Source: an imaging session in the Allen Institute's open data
# A motor cortex neuron that bursts in company for water and mostly alone at rest

For about twenty minutes, one neuron in a mouse's motor cortex controlled whether the animal got a drink. That neuron turned out to burst in two ways. During a trial it rose together with most of the cells monitored around it. Between trials and at rest it produced bursts that its neighbours largely ignored.

The neighbours had two modes as well. They surged together both in the task and at rest, but different cells carried the two kinds of surge. Late in the task the neighbours kept surging, the one neuron that mattered fell quiet, and the mouse missed eight of its last nine rewards. Minutes later, with nothing to gain, the neuron was bursting at full size again.

All of this comes from 23 hand-picked cells in one session in one mouse. It is a case history of a circuit, and the mechanisms offered for it are interpretations.

## The circuit and the task

The cells lay 125 micrometres below the surface of primary motor cortex, in the upper part of layer 2/3. Excitatory neurons in this layer combine input from the thalamus and other cortical areas with input from each other, and they pass the result to the deeper layers that send commands towards the body. In this five-month-old female mouse, excitatory neurons made the calcium indicator GCaMP6s, which brightens when a cell fires. A two-photon microscope measured their brightness about 19 times a second.

One cell, the conditioned neuron, was coupled to a motorised water spout. Each trial opened with the spout's withdrawal and a tone. Whenever the cell grew more than about 45% brighter than its baseline, the spout stepped towards the mouth, faster for brighter signals. The control signal followed the cell by about 0.1 s. Eleven or twelve steps within ten seconds brought the spout into reach, and a lick released water. A light flash of about two seconds followed every trial, and the next trial waited until the cell was quiet. The rule stayed the same for all 81 trials, of which 56 were rewarded.

The cells were also watched at rest, for five minutes before the task and about half an hour after it. The later rest included light stimuli, described below. The mouse's earlier training is not recorded.

In other work with this task, mice typically improved within tens of trials, and the conditioned neuron increased its activity more than most surrounding cells did (Daie and colleagues, 2026 preprint).

Activity is given here as a percentage of each cell's baseline brightness. A **burst** is an event that at least doubles a cell's brightness, which probably takes several spikes. One cell, the **partner**, tracked the conditioned neuron closely (correlation 0.65) and may share some of its light. The **neighbours** are the remaining 21. A **surge** is a peak in which their average climbs more than 55% above baseline.

## 1. The winning burst sits inside a sequence

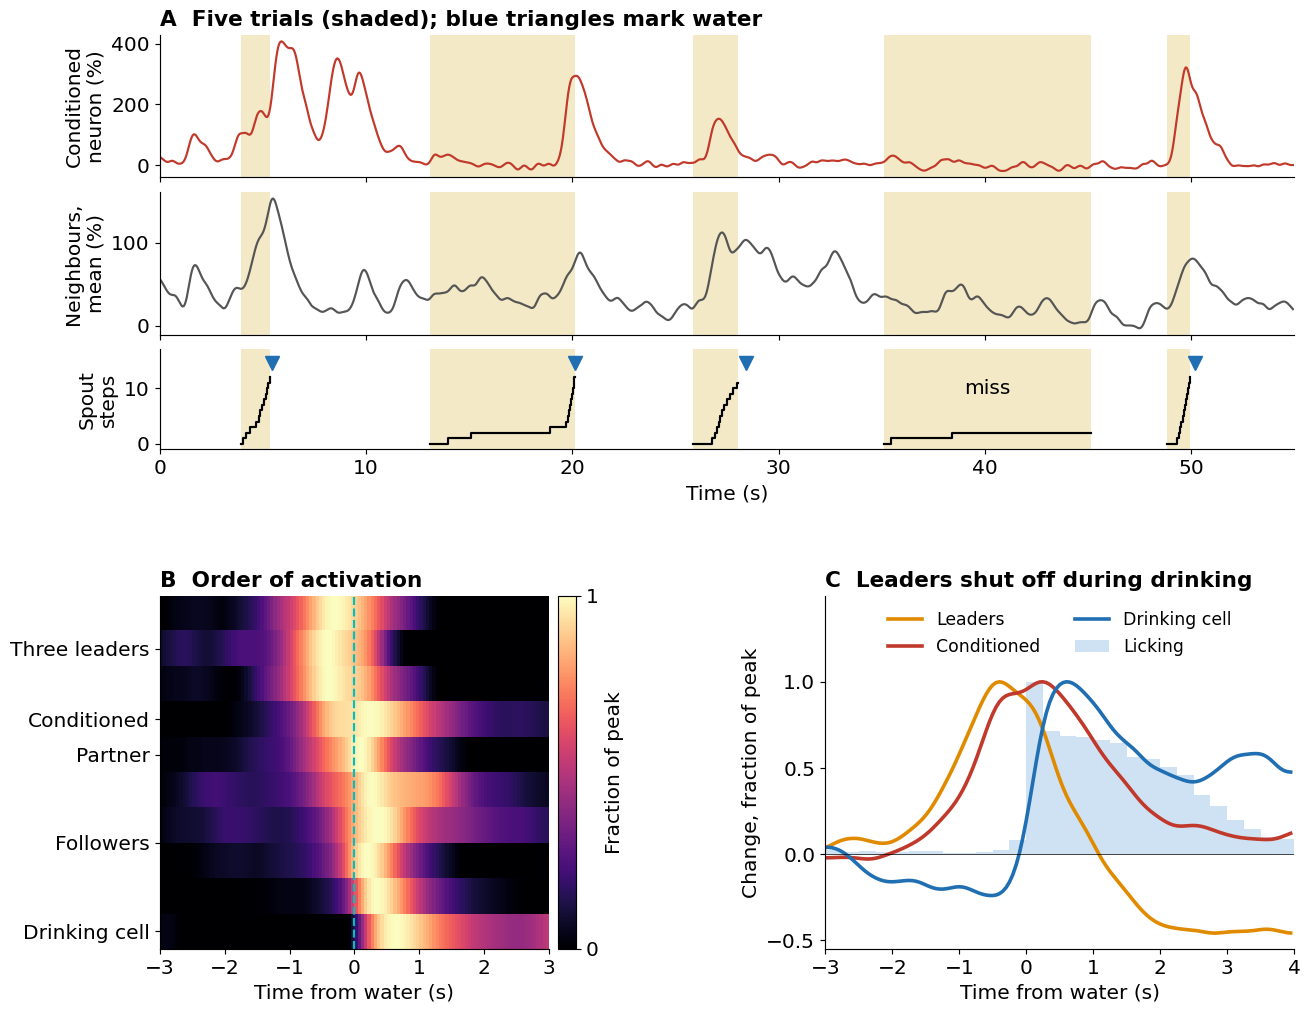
*A: Five consecutive trials. B: The ten cells with the largest rises around water delivery, averaged over rewarded trials. C: Selected cells compared with licking.*

The conditioned neuron usually won a trial in one stroke. It burst in 51 of the 56 rewarded trials and in 5 of the 25 misses. On a typical success, two thirds of the spout's steps came in the last second, and water followed the start of the burst by 1.2 s. Small fluctuations, some of them measurement noise, also nudged the spout. They carried it about halfway on a typical miss and all the way on five trials.

Seventeen of the 23 cells rose reliably as the spout arrived, and 13 still did once the glow shared by all cells was discounted. On average, the strongest responders came on in order. Three leaders reached half their peak about 1.1 s before the water. The conditioned neuron followed at 0.8 s, and four more cells between 0.6 and 0.1 s. The order was nearly the same on odd and even trials (rank correlation 0.93). The leaders' head start is its least certain part: about 0.35 s on slow trials, and absent on those won within 2.5 s.

The conditioned neuron therefore probably takes part in a wider motor event, perhaps a limb movement or a change of posture. The late cells could be reporting the approaching spout or preparing the first lick. Timing alone does not show that the leaders drive the conditioned neuron.

## 2. The leaders fall quiet during drinking

The mouse licked about eight times a second for the first two seconds after water arrived. Over those seconds the neighbours' average fell from 76% to 28% above baseline. This was mostly the surge running its course: they returned to their level before the trial, and surges without water faded almost as fast.

The leaders went further. They were already falling when the water came, and two of the three dropped reliably below their earlier level. Two to three and a half seconds after a rewarded surge they averaged 20% above baseline, against 58% after other surges in the task.

Only two cells were reliably raised that long after the water. The clearer one, the drinking cell in the figure, mirrored the leaders. It dipped at the start of a trial, stayed low during the approach and switched on with the first licks. It was still 60 to 70% above baseline five seconds later, when licking had almost stopped.

These cells thus mostly accompany getting the water, and few stay active while it is consumed. That would fit a patch of cortex concerned more with limbs or posture than with the tongue. The drinking cell also burst in about a third of resting surges, without any water, so it may follow a movement or posture more than the reward itself.

## 3. The same neuron bursts with and without its neighbours

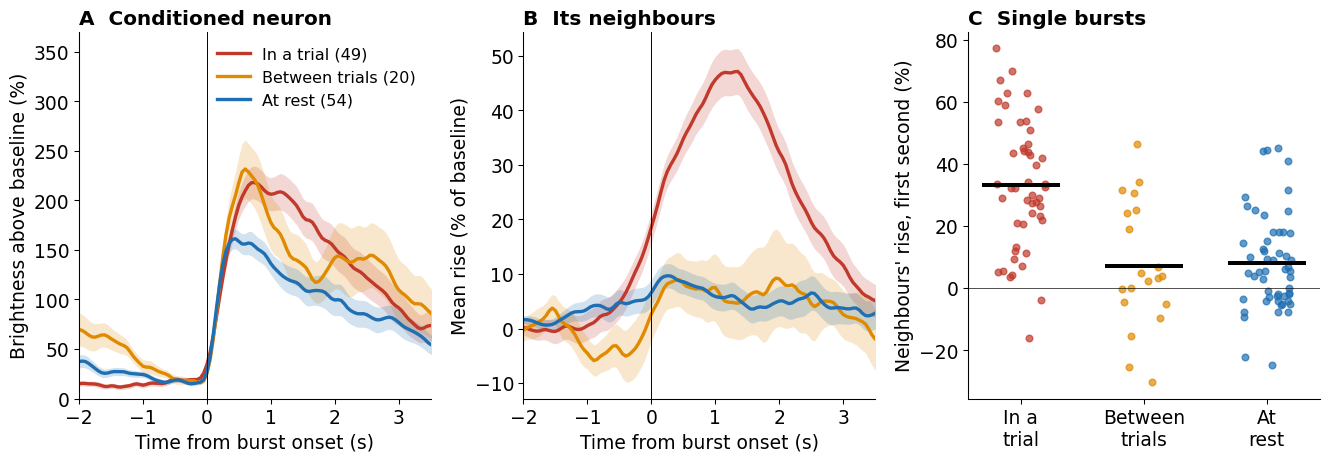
*A: Well-separated bursts of the conditioned neuron in three settings, with their numbers. B: The neighbours at the same moments. Bands show standard errors. C: Each dot is one burst, and bars are means.*

When the conditioned neuron burst during a trial, its neighbours rose by 33% of baseline in the following second. When it burst between trials they rose by 7%, and at rest by 8%. The small rise at rest was above chance, so the isolation was not complete. Still, 15 of the other 22 cells reliably accompanied bursts in trials, against 5 at rest.

Bursts at rest were smaller, with a median peak of 159% against 294% in trials, but size does not explain the difference. Among bursts above 200%, the neighbours rose by 30% in trials, 2% between trials and 12% at rest. Nor was the tone responsible, since bursts starting more than 2.5 s after it still came with a 30% rise. Discounting shared glow narrowed the contrast between trials and rest to 18% against 5%. Discounting brain motion narrowed it to 21% against 8%.

The hardest rival is the spout itself, which answers a burst only during trials and could excite the neighbours through sound or touch. It probably contributes, because steps without a burst were followed by a 10% rise. However, on 20 occasions when a burst set a stationary spout moving, well after the tone, the neighbours were already up by 15% in the quarter second before its first step. They also surged 32 times during the task with the conditioned neuron below burst level and the spout taking at most one step, though about a third of those surges followed its withdrawal.

Other work in rat motor cortex found neurons that follow the local population alongside neurons that fire independently, and showed that altering inhibition changes this coupling (Kells and colleagues, 2019). Here one neuron showed both habits, seconds apart. A plausible explanation is that it has two sources of drive. One is shared with its neighbours and is engaged when the mouse tries for water. The other is more private and can fire the cell at any time.

## 4. Task and rest call on different cells

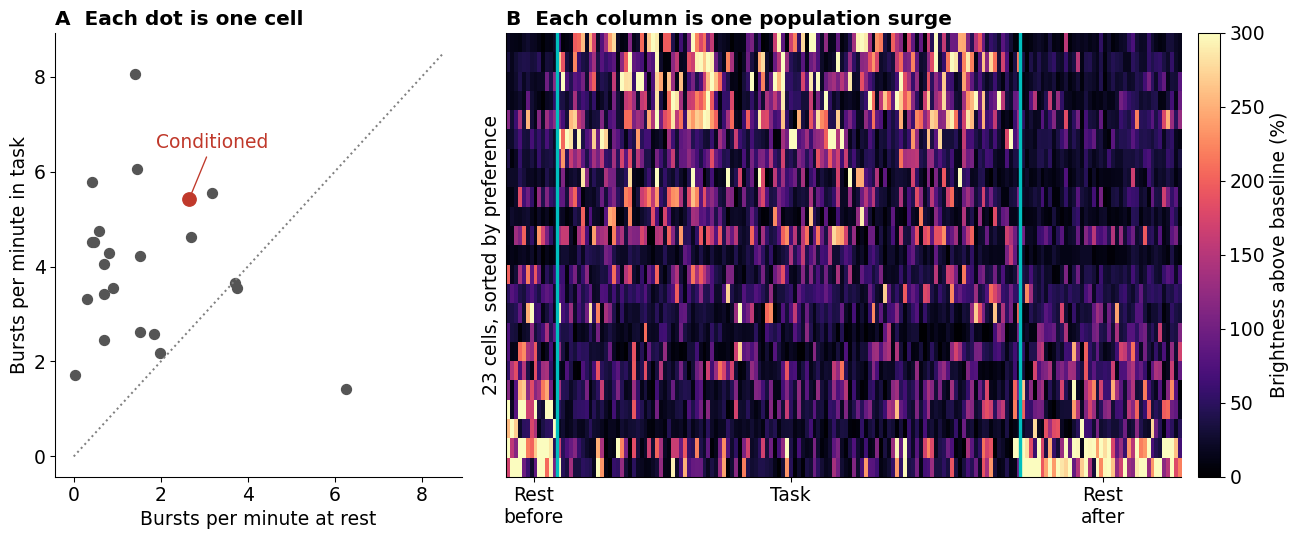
*A: Burst rates in the task and at rest; the dotted line marks equality. B: All 172 surges in time order. Cells favouring task surges are at the top.*

The neighbours surged 118 times during the task and 54 times in 26 minutes of rest. The two kinds of surge had almost the same average height, 82% and 81%, but different members. Two cells took part in 76% and 89% of resting surges, and in only 31% and 21% of task surges. Three others each took part in 42 to 45% of task surges and in 2 to 7% of resting ones.

A cell's share in one kind of surge said nothing about its share in the other (correlation −0.11). Membership alone identified 105 of the 118 task surges and all 54 resting surges, when judged from the patterns in other stretches of the session. Chance would give half. A uniform background glow could not produce such a difference. The resting pattern came through the task largely unchanged, with a correlation of 0.83 between before and after, and no later surge had the task pattern.

The conditioned neuron joined 63 of the 118 task surges, but mostly those at the spout's arrival, which its own burst had brought about. It joined about 90% of arrival surges and 30% of the others, where coincidence would give about 20%. At rest it joined 9 of 54, close to chance overall, although none of the 24 in the first ten minutes after the task, when it burst 39 times.

Resting surges came with two to three times the usual displacement of the brain, so they probably mark fidgets. Motion of the image is unlikely to be their source, since measured motion accounted for a tenth or less of the typical cell's variance. The simplest reading is that fidgeting and working for water are different actions with different ensembles. Context could also matter. In mice crossing ladders, layer 2/3 encodes equivalent grasps differently in different settings, and this depends on input from secondary motor cortex (Omlor and colleagues, 2019).

## 5. The task makes bursts more frequent and changes which cells are busy

The median cell burst 1.4 times a minute at rest and 4.1 times a minute in the task. It spent 2.7% and 10% of its time at burst level. Fifteen of the 23 cells more than doubled their rate. At rest, no monitored cell was bursting for 55% of the time, compared with 24% in the task.

Taken together, about 1,600 bursts in the task and 970 at rest had the same median peak, close to 180%, and the same width, 1.3 s. That likeness hides opposite changes in single cells. Eight cells made reliably taller bursts in the task, by about 50 to 80%, and five made bursts 20 to 45% smaller. The cells that gained most in rate also gained most in size (rank correlation 0.8), as expected if the task strengthens the drive to some cells and weakens it to others.

Resting rate did not predict task rate (rank correlation −0.05). Yet cells kept their ranks from the rest before the task to the rest after it (0.83), so the reshuffling was not noise. None of the five cells busiest at rest was among the 17 that rose with the spout's arrival. The busiest of all showed no reliable response to trial start, arrival or drinking, yet fell from about 6 bursts a minute at rest to 1.4 in the task.

Such a cell still registers that a task is under way, perhaps through sustained inhibition or the loss of an input that is active at rest. Hand-picking may exaggerate this division, because a cell could catch the experimenter's eye by being active in either state.

## 6. The conditioned neuron fades while its neighbours carry on

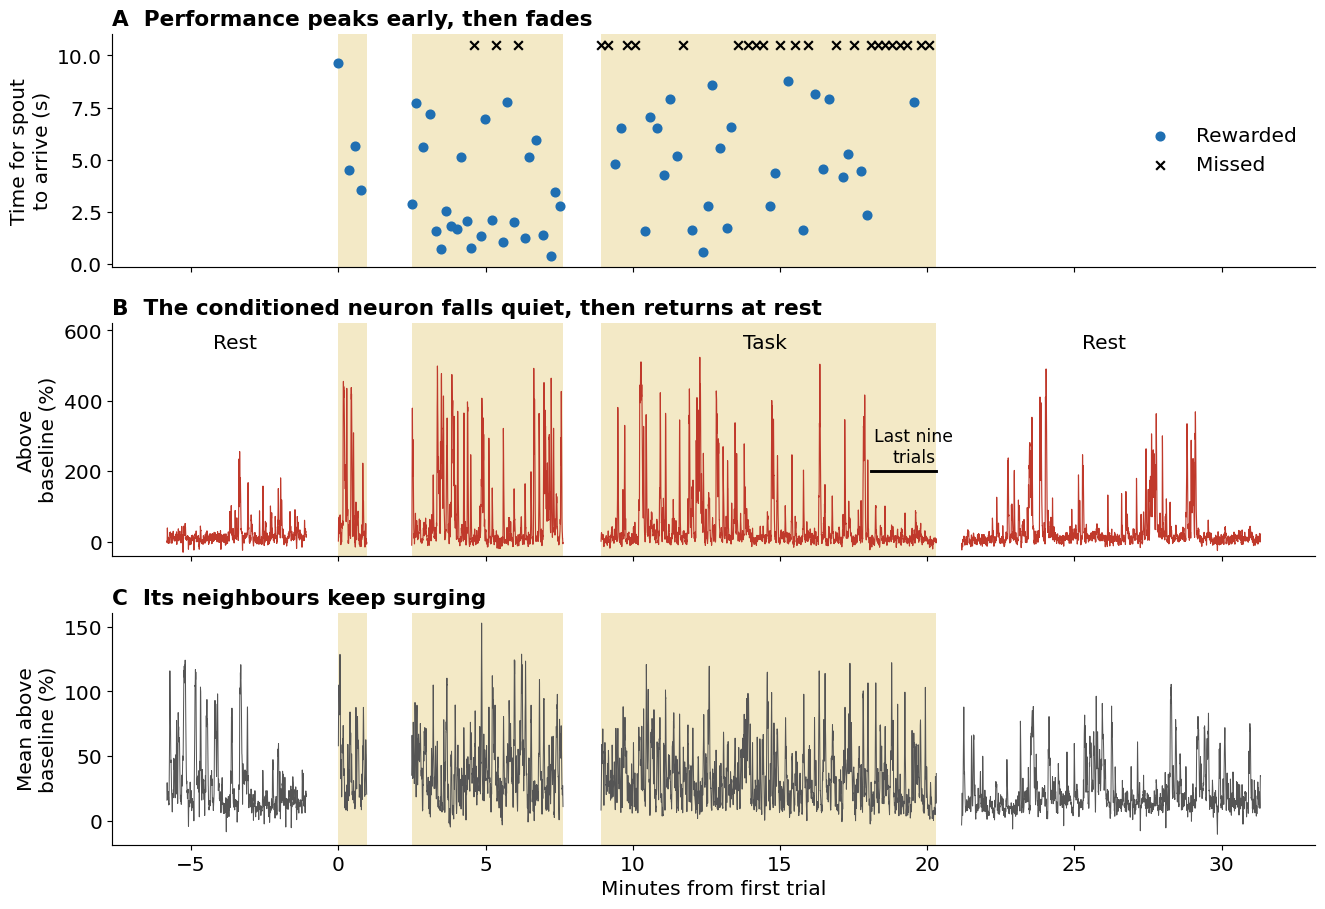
*The task (shaded), the rest before it and the first ten minutes of rest after it. Gaps are pauses in the recording.*

Performance peaked early. On rewarded trials the spout took a median of 5.6 s to arrive in the first eight trials, 2.0 s in the next 24, and 4.8 s after a pause of just over a minute. The early gain could be learning or simply warming up. It did not last: successive thirds of the task yielded 24, 20 and 12 rewards out of 27.

In the last third, the conditioned neuron's average activity was 58% lower than before, the largest proportional fall of any cell, and back at its resting level. The neighbours fell by 18% on average, although three cells, including the partner, lost 44 to 49%. Surges kept their height and slowed only from 7.3 to 5.7 a minute. In the last nine trials, a stretch picked out by eye, the neighbours surged 13 times while the conditioned neuron barely reached burst level twice. It also had lulls of two to three minutes at rest, both before and after the task.

The neuron kept its ties to its neighbours. Its bursts in trials came with as much company as ever, a rise of 35%, 29% and 37% in successive thirds, and its correlation with the neighbours grew from 0.1 to 0.4. It joined 58%, 60% and then 40% of surges, but the share expected from coincidence fell further, from about 40% to 16%. What nearly vanished were its well-separated bursts between trials, from eight or nine per third to one.

The cell had not been damaged or lost from view. Its baseline dimmed by about 5%, which made the fixed threshold slightly harder to reach, and the focal plane moved by about one micrometre. Within four minutes of the task's end it reached 490% above baseline, close to its largest task bursts. The mouse also still drank readily, with 20 to 22 licks per reward in every third, which argues against complete satiety.

The circuit's response to the start of a trial did weaken. Fifteen cells rose within about a second of the tone and the spout's withdrawal. On trials slow enough to separate this from the spout's arrival, about half of the 23 did, and the conditioned neuron was not reliably among them. On those trials the neighbours' rise shrank from 22% to 9% in the last third.

Mice in other tasks drift between engaged and disengaged states that last minutes and track arousal (Hulsey and colleagues, 2024). Waning engagement would fit the weaker response to the tone. Another guess is that the cell's private drive ebbed, so that the shared event less often pushed it into a burst. A reward tied to one neuron would be sensitive to changes that the population average hardly shows.

## 7. Neither training nor light leaves a clear after-effect

The conditioned neuron burst 1.9 times a minute before the task, 3.8 times a minute in the ten minutes after it, and 1.9 in the final ten minutes. This resembles a passing after-effect of training. However, the cell's resting bursts came in bouts, with counts per half minute 2.3 times as variable as random timing would give, against 1.3 for the median cell. With such clumping, the doubling could be chance (p = 0.19).

The flashes after trials were labelled as masking flashes, a usual control in experiments that stimulate neurons with light. No cell responded reliably to them on the 25 missed trials, where drinking could not interfere. The first and last ten minutes of the later rest carried the same label, and the last showed faint flashes about every 11 s.

During the middle part, left out of the resting figures above, 60 pulses of blue light each interrupted the recording for about 2.7 s. From half a second to two seconds after each interruption, activity differed from its earlier level by 0.3 ± 2.3% of baseline. What the cells did during the light is unknown, as is whether any had been made sensitive to it.

## What the session suggests

The rewarded neuron earned water mainly by bursting within a local event that could also happen without it, and that the approaching spout probably amplified. Between trials and at rest, the same neuron burst largely alone. When performance faded, the neuron burst less in and out of trials but kept its company. If this holds in other mice, success with a single-neuron interface may depend both on an ensemble the animal can call up and on slow swings in how readily the chosen cell fires.

